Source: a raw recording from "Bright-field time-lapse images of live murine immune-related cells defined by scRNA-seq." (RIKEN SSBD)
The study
The depositors filmed single live mouse cells in bright field, then isolated each with an automated cell picker and profiled it by single-cell RNA sequencing, which gave the cell its type. One set covers three cell lines (T cell, leukemia, hematopoietic progenitor); another covers primary blood CD4+ T, CD8+ T and B cells.

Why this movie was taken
It is one of many recordings in a collection pairing live images with sequencing-defined cell types; it was not chosen for any event. It shows one cell assigned to the T cell line, apparently imaged in a mixture of the three lines (inferred from the file name). No treatment or control is recorded; medium, temperature and substrate are unknown. Greyscale transmitted light, Nikon Ti2-E, 20x objective, one focal plane, no reporter: brightness is optical contrast and depends on focus. 30 frames, 1 min apart, 0 to 29 min. The field is a 32 x 32 µm crop, enlarged 4x (bicubic) from 100 x 100 pixels, 0.08 µm per pixel as shown, with fixed contrast and no frames dropped or averaged. The crop appears re-centred on the cell in each frame (inferred), so travel across the dish cannot be read.

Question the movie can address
What do the outline, size and internal bright-field texture of this cell do over 29 min, if they change at all?

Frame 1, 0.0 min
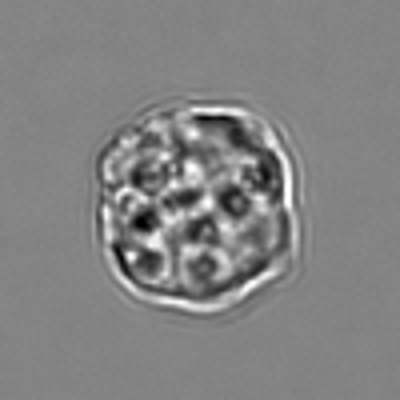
This is a single mouse lymphoid cell, assigned by its transcriptome to the T cell line. In such cells a large nucleus usually fills most of the volume, leaving a thin rim of cytoplasm with mitochondria, vesicles and lipid droplets. Beneath the membrane, an actomyosin cortex sets surface tension: balanced tension keeps the cell round, while local protrusion or weakening produces ruffles or blebs. Ion pumps and channels hold the volume steady. The recording asks whether outline, size or internal texture change over half an hour without any recorded stimulus.

At the start the cell is about 15–16 µm across, far larger than a resting blood T cell (typically 6–8 µm) and plausible for a growing, cycling line. It is compact and unpolarized, with no leading edge or uropod, but its cortex is not evenly rounded: the margin has flattened stretches and a blunt corner on one side. The edge is continuous, with no obvious large bleb, so the membrane appears intact, though bright field cannot prove viability. Inside, many rounded bodies of roughly 1.5–3 µm crowd the cell and no nuclear boundary stands out. They could be vacuoles, lipid droplets, nucleoli or chromatin clumps; their dark or ringed look depends partly on focal depth. Such heavy granularity may reflect active metabolism or early stress, which one frame cannot separate.

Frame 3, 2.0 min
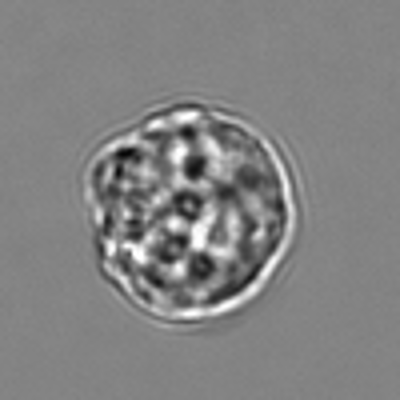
The cell is actively reshaping its surface: within two minutes its cortex relaxes on one flank and buckles on the other. At 1 min the flank above the former blunt corner swells outward. By 2 min that corner is gone and the side forms one smooth arc, while the opposite side has gained a broad shoulder above an uneven, slightly indented stretch. Probably actomyosin tension is being redistributed locally, with cytoplasm pushed toward weaker cortex, though rolling of an irregular cell could also present a new profile.

The width stays near 16 µm, within about a micrometre, so there is no clear swelling or shrinkage. Two ring-like bodies near the centre seem to hold position at first, then shift about 2 µm toward the shouldered side, while a third beneath them hardly moves, suggesting flow or rotation. Fine granules now crowd that side and the smooth flank looks clearer. The cell is therefore less symmetric than at the start, but this does not yet establish front–rear polarity.

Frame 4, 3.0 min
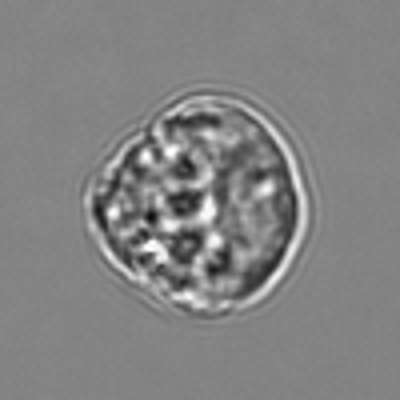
The cell is becoming more clearly two-sided: organelles gather toward a tapering end, while the opposite half bulges as a broad, smooth dome. In one minute the cortex on the dome side moves outward by about 1 µm. The uneven shoulder has become a single blunt point, its indented flank is now nearly straight, and a notch marks where dome and taper meet. Probably actomyosin tightens the tapering side while the dome side yields.

The dome's interior has lost most of its dark spots and streaks, leaving a pale half that could be the nucleus pushed aside or organelle-poor cytoplasm. The ringed bodies persist beside it. The upper ones edge toward the tapering end and the lower ones move about 1 µm the other way, a pattern best matched by the interior turning about 15–20° counterclockwise. Turning or rolling, not only cortical tension, may therefore have brought the taper and the pale half into profile. The outline is about 1 µm wider, but flattening or turning could explain that without a volume gain. This strengthens the case for asymmetry, though not yet for stable polarity.

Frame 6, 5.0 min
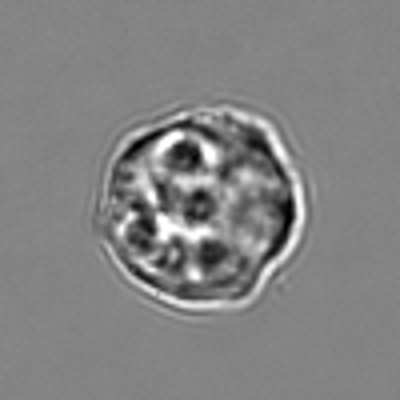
The cortex has dismantled the tapering end and is now drawing in elsewhere, so the taper was a transient shape rather than a stable rear. By 4 min the blunt point has broadened into a rounded side, and the margin between the two halves looks uneven and granular, probably ruffles or small folds of slack membrane. By 5 min a sharp indentation cuts in on the pale half's side, on the flank away from that uneven margin. Local actomyosin contraction is a likely cause.

The outline shrinks from nearly 18 to about 16 µm, mostly in the last minute. That more likely reflects rounding up or tilting than water loss, since thickness is unseen. The ringed bodies keep their order and shift only about 1 µm, which argues against in-plane rotation. Their darker, coarser look may come from a height or focus change. Organelles still avoid the pale half, so internal asymmetry outlasts the surface shapes and may be set by the nucleus.

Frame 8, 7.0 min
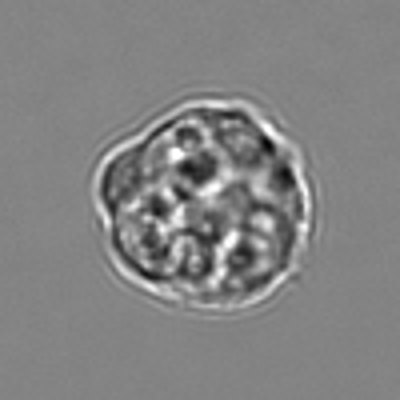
The cortex keeps remodelling instead of settling into one polarity. By 6 min the sharp indentation has relaxed into a smooth arc, so that contraction lasted only a minute or two. By 7 min the opposite, organelle-rich side pushes out a rounded, rather granule-poor lobe, bounded by a notch on one side and a shallow concavity on the other. It is probably pressure-driven, a broad bleb where the cortex is weak or detached, though an actin-built protrusion or a fold rolling into profile could look alike.

Inside, the upper ringed body stays within about a micrometre of its place, while two lower ones move roughly 2 µm toward the formerly pale half, mostly in the last minute. Curved bands and ringed structures now occupy that half, weakening my earlier suggestion that the nucleus sets a lasting asymmetry. Organelle flow, tilting or focus could each contribute. The width recovers to about 17 µm, so the earlier narrowing was not progressive shrinkage.

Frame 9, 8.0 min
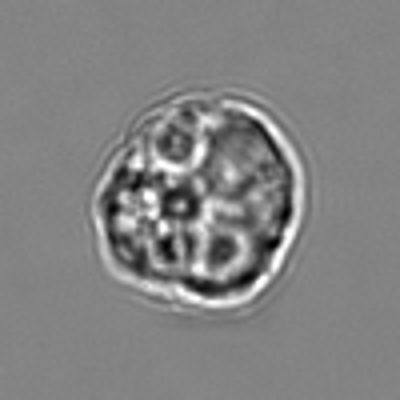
The lobe lasts only about a minute as a distinct protrusion: the cortex evens out around it, leaving a blunt angle. The lobe's tip hardly retreats. Instead, the neighbouring concavity fills out by roughly 1 µm and coarse granules now crowd the formerly clear region. Cytoplasm probably flowed in as the cortex re-formed beneath the membrane, which fits a broad bleb being absorbed, though tilting could also hide a lobe. The margin beside it looks thin and doubled, suggesting a membrane fold or an edge out of focus.

Inside, the ringed bodies shift about 1–2.5 µm toward the organelle-rich side, the upper one most, if matched correctly across the minute. The opposite upper flank becomes a smooth, pale dome again, so I discounted a lasting internal asymmetry too soon: it recurs, and a nucleus there remains possible but unproven. The cell stays about 17 µm across, so remodelling continues without obvious volume change.

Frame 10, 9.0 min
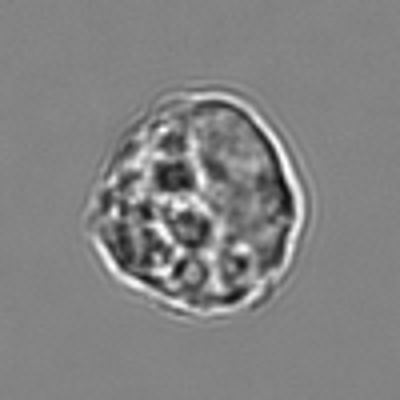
The cell sorts its contents again: organelles crowd one side, while a smooth, finely textured domain takes up most of the dome side. That domain now extends farther along the flank, and the bands that crossed it are mostly gone. A bright, nearly continuous line separates it from the organelles over about 8 µm. This strengthens the case for a large nucleus beside an organelle-filled cytoplasm, although bright field cannot distinguish a nuclear edge from packed organelle borders.

The four main ringed bodies, if matched correctly, shift together by about 1.5–2.5 µm toward the lower margin, while that margin moves only about half a micrometre. Shared displacement suggests bulk cytoplasmic flow or the cell rolling, rather than separate organelle transport.

The cortex sharpens the blunt angle on the organelle-rich side into a point with one straightened flank, so a taper recurs there, perhaps through renewed local tension. A small notch also appears beneath the pale domain. Width stays near 17 µm.

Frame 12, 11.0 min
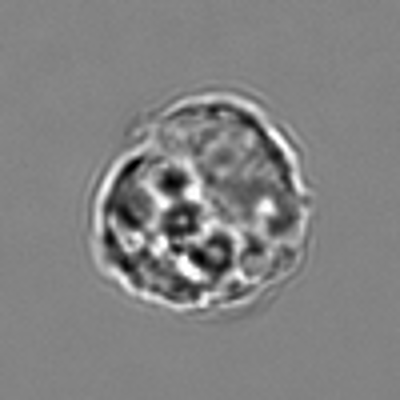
The cell cortex again dissolves the taper, and its two halves become separated by a surface cleft. By 10 min the point on the organelle-rich side has broadened into a blunt lobe beneath a small notch; by 11 min that lobe merges into a smooth arc. A new notch cuts in higher up, where the pale dome meets the organelle-rich half, with a faint flap outside it. Local cortical contraction or membrane folding could make this cleft. A notch alone is not evidence of cytokinesis, since earlier ones relaxed within minutes.

The pale domain now reaches this notch, so its border with the organelles runs more obliquely. If matched correctly, the two upper ringed bodies end within about 1 µm of their starting places, while the lower two shift roughly 1.5–2.5 µm toward the dome's flank. Unequal movement argues against purely rigid turning; flow, tilt or both remain possible. A faint round body inside the pale domain could be a nucleolus, modestly supporting a nucleus there. Width stays near 17 µm, so volume loss is not evident.

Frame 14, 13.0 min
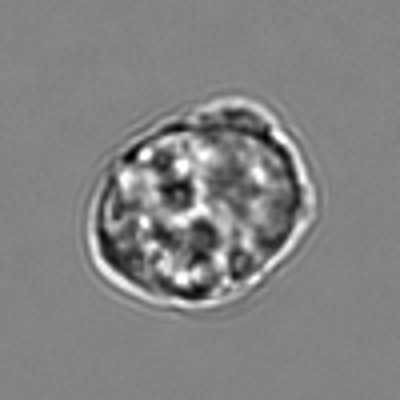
The cell cortex has released the upper cleft and set off a thin cap at the top of the former dome, a form that fits a bleb. By 12 min the cleft is shallow, its flap is gone, and the opposite flank draws inward, narrowing the dome into a shoulder. By 13 min a dark arc, continuous with the body's edge, underlies a cap about 7 µm wide and 2 µm high. The arc may be cortex left behind or rebuilt beneath raised membrane. Because the cap's outer edge barely advanced, the body could instead have drawn back from it, or a membrane fold could lie at another height.

The three main ringed bodies mostly keep their order and shift about 2 µm toward the cap's end of the cell over two minutes, chiefly in the second, so flow or tilting carries them together. The formerly smooth domain becomes mottled and its organelle border breaks up, weakening my nuclear reading, though a change in focus or tilt could mask a nucleus. The cell now elongates obliquely, to about 18 µm long and 15 µm across, while its projected area changes little, so this is a change of shape or tilt rather than swelling.

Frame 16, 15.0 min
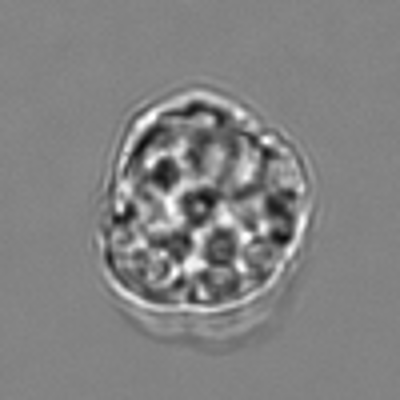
The cell absorbs the cap into its body, rocks clockwise, then swings its outline the other way while a thin veil forms at the opposite end. By 14 min the arc beneath the cap is gone and dark granules fill a larger lobe, undercut by a new notch. Cytoplasm entering the cap fits a bleb, though not conclusively. In that minute the interior turns together by about 10–15° clockwise, with the ringed bodies nearly keeping their spacing, which suggests slight rocking of the whole cell.

In the next minute the lobe tip swings about 30° counterclockwise and the outline becomes upright, with an indentation on each flank. The contents do not turn with it as one: the middle and lower ringed bodies shift side by side by nearly 2 µm, and only the upper one lags. Cortical reshaping, or rolling that brings a new profile into view, therefore explains this better than whole-cell turning in the plane. The cell stays elongated, with no clear volume change.

The veil extends about 2–3 µm beyond the lower margin and holds no granules. It is probably a lamellipodium-like sheet or membrane ruffle, but an out-of-focus edge of a tilted cell could look similar. Curved bands now cross the former pale domain, perhaps a folded nucleus or packed organelles.

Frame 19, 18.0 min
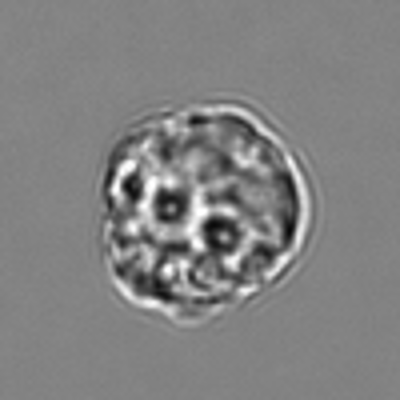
The cell stretches and then rounds up again within three minutes, so its cortex is still cycling rather than fixing an axis. The veil is gone by 16 min, leaving no lasting protrusion. That fits a short-lived ruffle, though a defocused edge remains possible. Meanwhile a lobe rises at the opposite end. By 17 min it is a pale cap above a dark arc, and the cell is about 19 µm long and 15 µm across, its long axis having swung nearly upright. By 18 min the cap has merged into a rounder outline about 16–17 µm across, and a low bulge, roughly 5 µm wide, appears at the lower margin. Cortical weakening at one pole, then contraction pushing cytoplasm toward another, could link these events, but tilting could also shorten the outline.

The three main ringed bodies keep their order while their line turns counterclockwise by about 25°, mostly after 16 min and by unequal amounts, so some turning of the cell probably accompanies flow. The lower one darkens and gains a bright centre, likely by changing height. The organelle-poor domain returns beside them at 16 min and stays recognizable, though mottled, modestly restoring the case for a nucleus.

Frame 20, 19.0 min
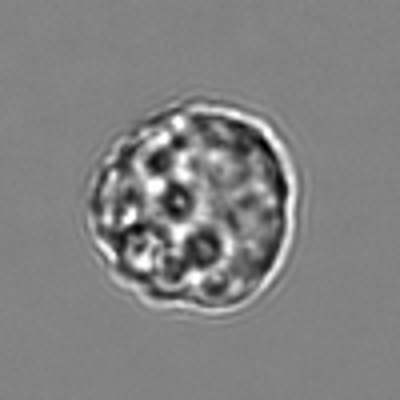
The cell now turns almost as a solid body, roughly 35° clockwise in one minute, reversing the counterclockwise turning of the previous minutes. The three main ringed bodies keep their order and nearly their spacing: the outer two swing about 2–3 µm around the middle one, which moves about 1 µm or less. Two fainter bodies near the lower margin, and the pale patches of the organelle-poor domain, shift in the same sense. Organelle flow alone would not readily preserve this arrangement. A shallow dent on the pale domain's flank also appears to travel along, suggesting that the cortex turns with the interior.

The reversal argues against sustained rotation; passive rocking on a weak attachment, or uneven cortical forces, could explain it. The lower ringed body's bright centre dims, so some tilt probably accompanies the turn. The low bulge no longer stands out, either absorbed or carried into a new profile. Width stays near 16–17 µm, without evident volume change.

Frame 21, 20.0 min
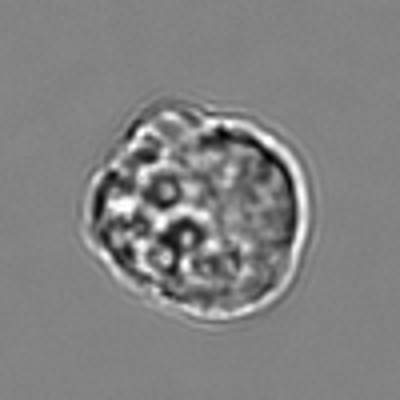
The cell stops turning and segregates its contents again, while a clear-centred lobe rises from the organelle-rich side. The three main ringed bodies keep the same alignment and shift together by about 1.2–1.7 µm toward the lobe, so the previous clockwise turn did not continue. Meanwhile the opposite dome moves outward by nearly 1 µm and loses its dent, and its interior becomes a broad, finely mottled domain. Tilting that brings a large nucleus into clearer profile would fit this, and the domain's return supports a nucleus there, but cytoplasmic flow past it is also possible.

The lobe is about 6 µm wide, notched on both sides, and pale near its tip with dark material at its base. A bleb is likely, although a membrane fold could look similar. The brighter centres of several ringed bodies probably reflect a change in height or focus. The outline widens by about 1 µm, to 17–18 µm, which is within its earlier range and no evidence of swelling.

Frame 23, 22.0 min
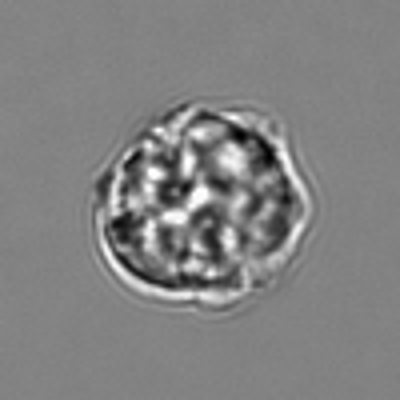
The cell's cortex reabsorbs the lobe within a minute, then loosens at several places at once. By 21 min the lobe and its notches have merged into a smooth, nearly lens-shaped outline, with organelles beneath its former site, which fits a bleb refilling as cortex re-forms. By 22 min the dome side bears two thin, granule-free crescents outside a dark inner contour, with a blunt corner between them, while a low bulge and a doubled edge mark other flanks. Several shallow blebs or ruffles are likely; folds seen at another height could look similar.

The upper ringed body stays within about 1 µm and the middle one shifts roughly 1.5–2 µm, but the lower one can no longer be matched confidently, so rotation is limited. The mottled domain keeps a curved border at 21 min, then breaks into coarse bright and dark patches. Tilt or focus probably explains such rapid change better than new organelles or chromatin condensation. The outline narrows from 17–18 to about 16.5 µm, and its projected area falls by roughly 8% in the last minute. Rounding up or tilting is likelier than water loss, since thickness is unseen.

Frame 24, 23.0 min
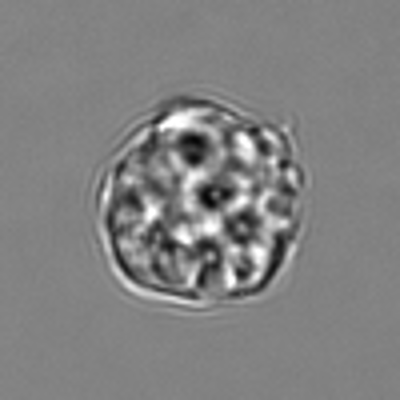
The cell probably rolls, carrying organelles into the half where I placed the nucleus. Two ringed bodies near the centre, if matched correctly, keep almost the same spacing and alignment while moving together about 3 µm toward the former dome flank, whose outer margin draws in slightly. Coarse granules now crowd that flank, while the opposite side takes on a finer, greyer texture. This near-reversal in one minute fits rolling out of the focal plane better than transport of single organelles, though bulk flow could contribute. A darker body now stands out above them, possibly rotated into focus, but I cannot trace its origin.

The cortex has lost the two broad crescents and the blunt corner between them. In their place is a scalloped edge with bumps about 1 µm across, perhaps small folds or blebs as slack membrane is gathered in. A pale, shallow cap forms at the upper pole. Width falls slightly to about 16 µm, within its earlier range, so there is no clear volume loss.

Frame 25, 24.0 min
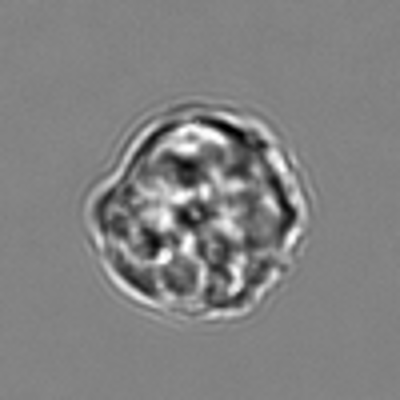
The cell probably rocks partly back, while its cortex trades many small folds for a few broader shapes. The two central ringed bodies and the dark body above them, if matched correctly, keep their order and move about 1.5–2.7 µm away from the flank they approached a minute ago, more than the outline itself shifts. That flank loses its coarse granules and regains a grey, finer patch. Such quick reversal fits rolling or back-and-forth flow better than directed transport. The dark body becomes fainter and less round, suggesting a height change.

The scalloped edge gives way to a thin, granule-free crescent outside a dark contour: a shallow bleb, or a fold at another height. The upper cap merges into a smooth arc, and a notch now sets off a blunt lobe beside it, probably through uneven cortical tension.

A grey, bright-rimmed body about 3 µm wide now stands out near the lower margin. It could be a vacuole or nuclear lobe rolled into view. Width returns to about 17 µm, within its earlier range.

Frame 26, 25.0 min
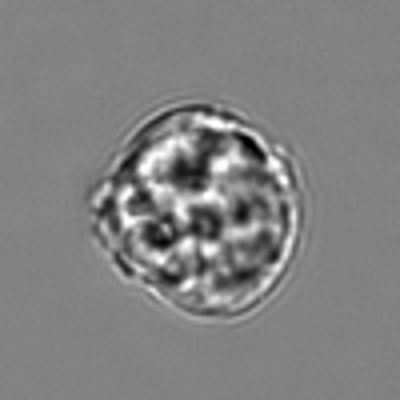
The cell's cortex now smooths one side and gathers the other, while the interior largely stops travelling. On the flank that carried the thin crescent, most of the crescent, the blunt corner and the uneven margin below become one smooth arc, consistent with a shallow bleb or fold being drawn in. On the opposite side, the notch grows shallow and the blunt lobe becomes a low, crinkled point with a doubled edge beneath it. Slack membrane probably folds there as the lobe is pulled in, although tilting could expose existing folds.

The central ringed body, its neighbour toward the crinkled side and the dark body above shift only about 1 µm or less, so large in-plane rocking has paused. The neighbour gains a bright centre, and dark bodies replace the finer patch by the smoothed flank, suggesting tilt or a focus change. The bright-rimmed body is no longer recognizable, so my vacuole or nuclear-lobe reading weakens; overlapping borders could have made it. Width is about 16–17 µm, without clear volume change.

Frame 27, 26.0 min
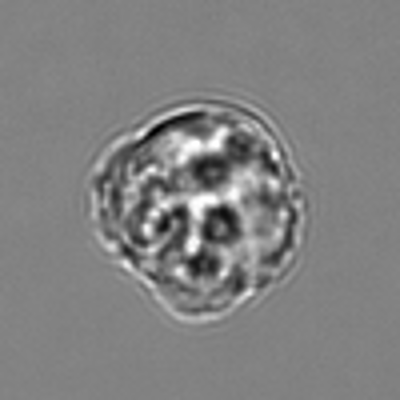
The cell's cortex loosens again on the organelle-rich side: the crinkled point, which looked gathered in a minute ago, becomes a broad, low lobe about 8–9 µm across, notched at its upper edge. Curved bands run inside its thin margin, so slack membrane unfolding over a persisting inner contour, or a shallow bleb, is likely; tilting could also expose it. The opposite upper flank swells by roughly 1 µm, while the lower flank beneath it draws in and leaves a blunt lobe at the lower pole, probably because cortical tension is uneven.

The interior moves again, turning about 10° clockwise as the central ringed body and the dark body above it shift by about 1–2 µm toward the smoother flank. The upper one gains a paler centre. The neighbour beside the new lobe becomes elongated and hard to match, and the dark bodies near the smoother flank give way to fine grey texture. Slight whole-cell turning with tilt, perhaps with flow, fits this better than organelle remodelling, so last minute's pause was brief. Width stays near 17 µm, without evident volume change.

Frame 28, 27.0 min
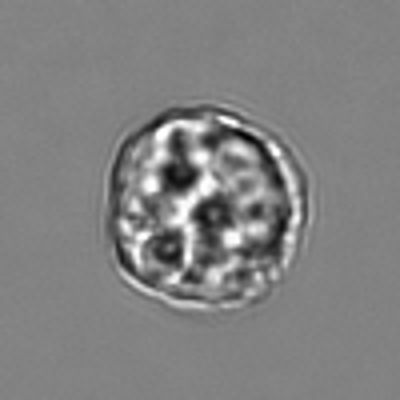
The cell turns almost as a solid body again, about 30–35° counterclockwise in one minute, while its cortex rounds up. Around the central ringed body, which shifts only about 1 µm, the dark body above and the ringed neighbour toward the former lobe swing about 2–2.6 µm, nearly keeping their distances. The bright border between them and the fine grey patch turn the same way. This fits whole-cell turning better than organelle flow, and it opposes the 19 min turn, supporting back-and-forth rocking. The neighbour regains a round, ringed form, so its elongation last minute was probably tilt or focus.

The broad lobe and notch flatten into a smooth arc, as expected if the cortex draws in slack membrane or a shallow bleb. On the opposite flank, a thin crescent now lies outside a dark contour, probably another shallow bleb or fold, with fine scallops below it. The outline narrows to about 16 µm, within its earlier range, so rounding or tilt is likelier than volume loss.

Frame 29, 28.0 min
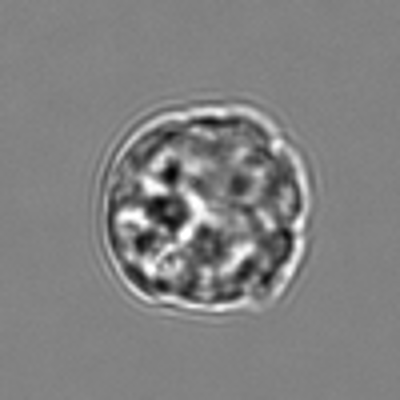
The cell probably rolls as a body, carrying its organelles toward the lower pole and bringing a finer-textured domain into view behind them. The dark body, the central ringed body and a smaller dark body above them, if matched correctly, move together about 2.5–2.9 µm, keeping nearly the same order and spacing while the outline stays put. The bright border between the first two shifts the same way, so last minute's counterclockwise turn does not continue. The dark body gains a pale centre and the central one fades, as expected if their heights change, though bulk flow could contribute.

The grey domain now occupies much of the upper half and contains a dark spot about 1.5 µm wide. This modestly favours a nucleus with a nucleolus, though a cytoplasmic body remains possible.

On the flank that carried the thin crescent, the cortex now shows low, broad lobes separated by small notches, probably shallow blebs or folds pinched by uneven tension. The opposite side is smoothly curved. Width stays near 16 µm, without evident volume change.

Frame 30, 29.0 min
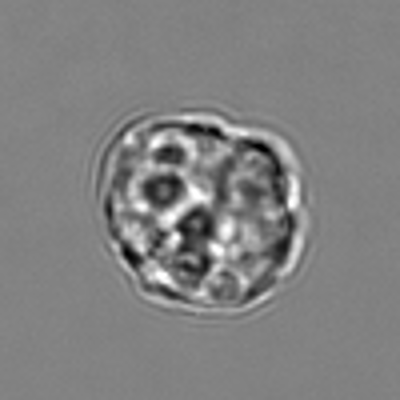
The cell probably rocks part of the way back, while its cortex loosens along the flank beside the grey domain. The small upper dark body, the ringed body below it and the former central body, if matched correctly, keep their order and move together about 1.5–1.9 µm toward the upper pole, although the outline's top edge draws slightly inward. This reverses much of the last minute's shift and fits rolling better than directed transport. All three look crisper, and a rounded body about 2 µm wide appears at the lower margin, suggesting tilt or focus change.

The grey domain stays on the same side, but a dark band now crosses it and its spot blurs, so a nucleus with a nucleolus remains unproven. The low lobes there give way to a pale crescent outside a thick dark contour, probably a shallow bleb or fold.

At about 16 µm, the cell ends near its starting width. Over 29 min it remodels repeatedly, without lasting polarity, division or visible rupture.

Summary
A lymphoid cell of the T cell line holds its shape through a tensed actomyosin cortex. Where that tension weakens, cytoplasm can push the membrane outward. Where it rises, the surface draws in. This cell remodelled continually for 29 min without settling on a front or rear. A taper formed at 3 min and was gone by 4–5 min. A sharp indentation at 5 min had relaxed by 6 min, and a lobe at 7 min was absorbed by 8 min. A cap, probably a bleb, stood out at 13 min and merged by 14 min. From about 13 to 17 min the cell stayed elongated, about 18–19 µm long and 15 µm across, while its long axis swung nearly upright; it rounded up at 18 min. Another lobe came and went at 20–21 min, followed by crescents, scallops and folds to the end.

The interior also moved. It turned almost as a solid body clockwise at 19 min and counterclockwise at 27 min, with smaller turns at 3, 14, 17 and 26 min, and rolling is probable at 23–24 and 28–29 min. An organelle-poor domain, possibly the nucleus, repeatedly appeared and broke up.

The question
The movie answers partly. It answers clearly for outline: the margin changes within minutes, through lobes, notches and folds that rarely last more than one to three minutes (0, 8, 18, 24 and 29 min show different margins), with one longer elongation at 13–17 min. It answers fairly well for projected size: width stays mostly 16–18 µm and begins and ends near 16 µm, and projected area varies by only about 5% around its mean, with no clear trend. Volume is not measured, because thickness is unseen. It answers only partly for texture: ringed bodies and a finer domain rearrange repeatedly, but one focal plane cannot separate rolling, flow and focus from real organelle or nuclear change. I saw no division, lasting polarity or visible rupture. Two other T-line cells from the collection likewise change outline while staying compact, whereas a leukemia cell and a progenitor cell are clearly elongated; so few cells cannot define each type.

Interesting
1. The cell turns back and forth, about 35° clockwise at 19 min and about 30° counterclockwise at 27 min, with ringed bodies nearly keeping their spacing. Weak attachment or uneven cortical forces could cause this; passive drift in the medium is also possible. Turning is fairly certain, its cause is not. Compare tethered and loose cells, fixed beads, and myosin inhibition with blebbistatin.

2. Brief lobes and crescents suggest blebbing, which could mean normal cortical remodelling, amoeboid exploration or early stress. In other cells blebs grow within tens of seconds, and contraction of the re-formed cortex can retract them [PMC9337749], so one-minute sampling misses their growth. Primary T cells also bleb when Arp3 is reduced [PMC7028084]. Confidence is moderate, since folds look similar. Image membrane and F-actin reporters every few seconds, with annexin V and a viability dye.

3. Ringed bodies stay recognizable for minutes beside a recurring organelle-poor domain. The two other T-line cells lack such crowding, and their coarse internal contrast is about half as strong, so this may be a state of this cell, or its focus, rather than a feature of the line. The bodies could be vacuoles, lipid droplets or lobes and clumps within the nucleus; the domain could be the nucleus. Confidence is low for both identities. Stain DNA, neutral lipid and acidic compartments, and take z-stacks.

